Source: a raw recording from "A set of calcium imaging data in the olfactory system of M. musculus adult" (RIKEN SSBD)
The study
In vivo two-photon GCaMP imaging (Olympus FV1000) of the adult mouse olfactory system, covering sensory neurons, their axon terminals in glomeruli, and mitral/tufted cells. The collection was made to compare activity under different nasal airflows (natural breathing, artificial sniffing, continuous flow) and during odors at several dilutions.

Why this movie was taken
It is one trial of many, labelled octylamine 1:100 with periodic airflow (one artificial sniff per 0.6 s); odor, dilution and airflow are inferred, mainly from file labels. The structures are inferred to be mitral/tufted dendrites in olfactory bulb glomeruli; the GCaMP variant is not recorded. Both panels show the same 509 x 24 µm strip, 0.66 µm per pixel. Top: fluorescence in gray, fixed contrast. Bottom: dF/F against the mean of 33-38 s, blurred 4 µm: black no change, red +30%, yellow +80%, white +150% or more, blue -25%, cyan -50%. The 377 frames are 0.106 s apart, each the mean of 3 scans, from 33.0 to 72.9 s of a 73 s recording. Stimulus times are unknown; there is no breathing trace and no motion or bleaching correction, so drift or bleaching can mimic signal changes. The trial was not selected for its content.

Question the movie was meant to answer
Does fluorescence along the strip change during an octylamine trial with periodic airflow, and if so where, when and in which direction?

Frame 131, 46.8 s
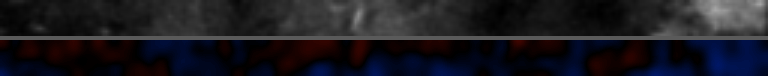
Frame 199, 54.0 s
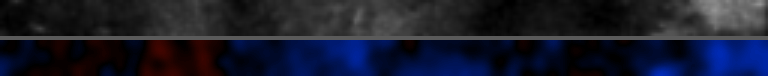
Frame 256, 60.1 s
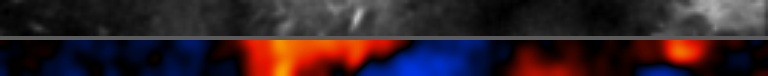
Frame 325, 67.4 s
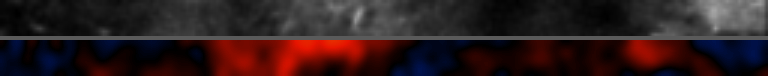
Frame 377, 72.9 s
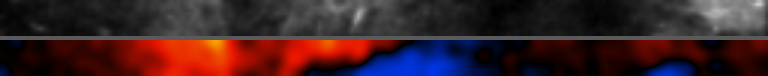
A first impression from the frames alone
The late second rise has a different footprint from the odor response. Seen: the odor response (55.7-60.3 s) has a sharp outer edge toward the early patch, and tissue just beyond that edge stays near or below its mean. From about 66 s the late rise spreads past this edge to the margin of the early patch. Inside the far half it forms an arch around a weaker pocket, and the processes that responded most to odor no longer dominate. Notes: the far half returned to its mean first, and similar late rises occur in three comparison trials. Inference: residual octylamine on the same axons should redraw the same map at lower gain, and leftover calcium should only decay. A new footprint suggests other dendrites or cells join in, such as sister tufted cells, a neighbouring tuft, rebound after inhibition or centrifugal input. A slow axial shift revealing other dendrites is the main rival.

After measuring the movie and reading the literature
Late after-odor glow uses a different map
In four of four trials, several seconds after an odor response ended, one patch of the mouse olfactory bulb slowly brightened again and the brightening reached a border strip that the odor had barely lit; whether nerve activity or a small change of focus caused it is untested.

What cannot be tested comes first: there is no structural channel, blank trial or odor sensor, so a small change of focus and odor held in the nose both remain possible.

During octylamine, a central patch in this strip of olfactory bulb, probably mitral/tufted dendrites of a glomerulus, rose sharply and pulsed with each artificial sniff. Most of it fell to near baseline at about 62 s and then climbed again, in 4 of 4 trials. Is the second rise the first repeated at lower gain?

Not quite. Each map is reproducible within its own epoch (split-half 0.99), yet the two correlate at 0.83; in a common late window the four trials give 0.76, 0.58, 0.81 and 0.87. The firmest difference is a strip about 12 um wide facing the early patch. It gained 1.8-3.0 gray units in the odor plateau and 7.5-8.5 late, in 4 of 4 trials; pre-odor windows never exceeded +0.03 dF/F. The second difference is that the spot responding most to odor lost its lead, from about 1.4 to 0.7 times the neighbouring arch. This holds in 2 of 2 periodic trials and not in 2 of 2 continuous ones.

Several measurements cut against a new footprint. Without the margin, onset and late maps correlate at 0.81-0.86. Under continuous flow a scaled odor map explains late dF with R2 0.94-0.95. The margin itself responded to odor onset, and the outermost strip is mainly spill. Much of the change is therefore reweighting.

Sniff locking separates the two rises, with a limit. In the arch, a unit of mean brightening carried about 0.55 units of extra sniff modulation in odor, but 0.07 late here and 0.23 in the repeat. In the margin, modulation fell in both periodic trials, while the neighbouring near patch stayed fully locked. However, fractional modulation in the arch fell only here; in the repeat it was unchanged, as simple brightening by drift would give.

My best explanation, at about 45%, is slow after-odor activation, perhaps rebound from inhibition, weighted toward different dendrites. Lateral movement of the patch was at most 0.2 pixel and left-side puncta were stable, but axial shift keeps about 25%, and retained odor about 20%.

The nearest opened paper reports distinct, persistent post-odor patterns across glomeruli in awake mice (PMC13066794). What is left as new is redistribution inside one patch. All four trials share one odor and one field, so the claim reaches no further than this patch. The likely source paper could not be read.

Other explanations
1. Slow axial shift or swelling locked to trial or odor: about 25%, untested. For: no structural channel; central high-pass correlation with baseline is 0.91 late (but also 0.91 during odor); arch fractional sniff modulation in Oca_16 is unchanged (0.20 to 0.21), as pure brightening of the same tissue would give. Against: that fraction fell here (0.19 to 0.11-0.16) and in the margin in both periodic trials (0.13 to 0.01-0.06); lateral shift of the patch at most 0.2 px; left puncta stable; same margin dF (7.5-8.5) in 4 of 4.
2. Odorant held in mucus or line giving tonic receptor input, with axons recovering from adaptation: about 20%. For: would explain a rise with little sniff locking. Against: needs a trough first and a margin gain. The simple version (same airflow-gated input at lower gain) leaves +0.39 in cols 70-82 and -0.34 in the core here, but is not excluded inside the patch in continuous trials, nor fully by locking in Oca_16 (0.23 versus 0.55 per unit rise).
3. Border cells, glia-like slow signal or out-of-focus neuropil: about 8%. The position fits; nothing identifies cell type.
4. Spill from early-patch events: explains much of cols 70-76, not 76-82 (pre-odor slope 0.07-0.31; late rise after removal +0.55, +0.59, +0.34, +0.35). About 2%.
5. Leftover calcium: rejected for the arch (rises from near baseline in 4 of 4); a core tail exists in periodic trials.
6. Display scaling or sniff-phase sampling: rejected by phase-matched maps in periodic trials.

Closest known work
Nearest: PMC13066794 (passages read): awake Thy1-GCaMP6f mice, mitral/tufted glomerular dendrites; OFF responses come from ensembles distinct from and anticorrelated with ON, odor information persists up to about 50 s, suggested release from inhibition. Same: post-odor map differs from odor map, long-lasting, same inferred tissue. Differs: unit is the whole glomerulus; no artificial-sniff locking in the passages read; here maps are positively correlated (about 0.6-0.9), not inverted. What is left as new: redistribution inside one patch, and weak sniff locking of the late rise.
PMC6597857 (passages read): sister tufted cells of one glomerulus differ in inhalation-linked dynamics; prolonged excitation discussed. During odor, not a late after-odor rise.
PMC3578271 (passages read): OFF cells among juxtaglomerular neurons, responders mostly within about 20 um of the glomerular border. Transient OFF in dye-loaded neurons.
PMC6265328 (passages read): microdomains within glomeruli, rare (about 5%) in OMP-intact bulbs; sensory axons, during odor.
PMC5890244 (passages read): sister mitral/tufted diversity, first sniff only.
PMC3610170 (passages read): offset can appear to evoke responses through sniff bursts in awake mice; here artificial periodic flow and continuous-flow repeats argue against that.
PMC4585128 (passages read): habituation after 30 s odor; no delayed rise in the passages read.

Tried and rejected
Lateral motion; near-duplicate frames and saturation; sniff-phase sampling; detector offset, using dF; unequal late windows (common window); pre-odor null windows. Early-patch spill explains much of the outer strip only. A scaled odor map plus spontaneous and sniff maps still left +0.24 in cols 70-82 here, +0.29 in Oca_16 and +0.11 to +0.14 in continuous trials. The idea that the arch is wholly new was rejected. My earlier argument that fractional sniff modulation excludes drift was dropped for the arch because Oca_16 does not show the fall. Margin leading the patch holds in the 2 periodic trials only. One search failed because the quota was used. Axial drift could not be tested.
Could processing produce it? Each frame averages 3 scans (0.106 s), short against a 0.6 s sniff and equal in all epochs. The 4 um display blur was not used; I worked from the lightly smoothed gray panel with about 1.6 um smoothing for maps. The excerpt starts at 33 s and ends at 72.9 s, so the end of the rise is unseen. A single optical plane leaves axial effects open.

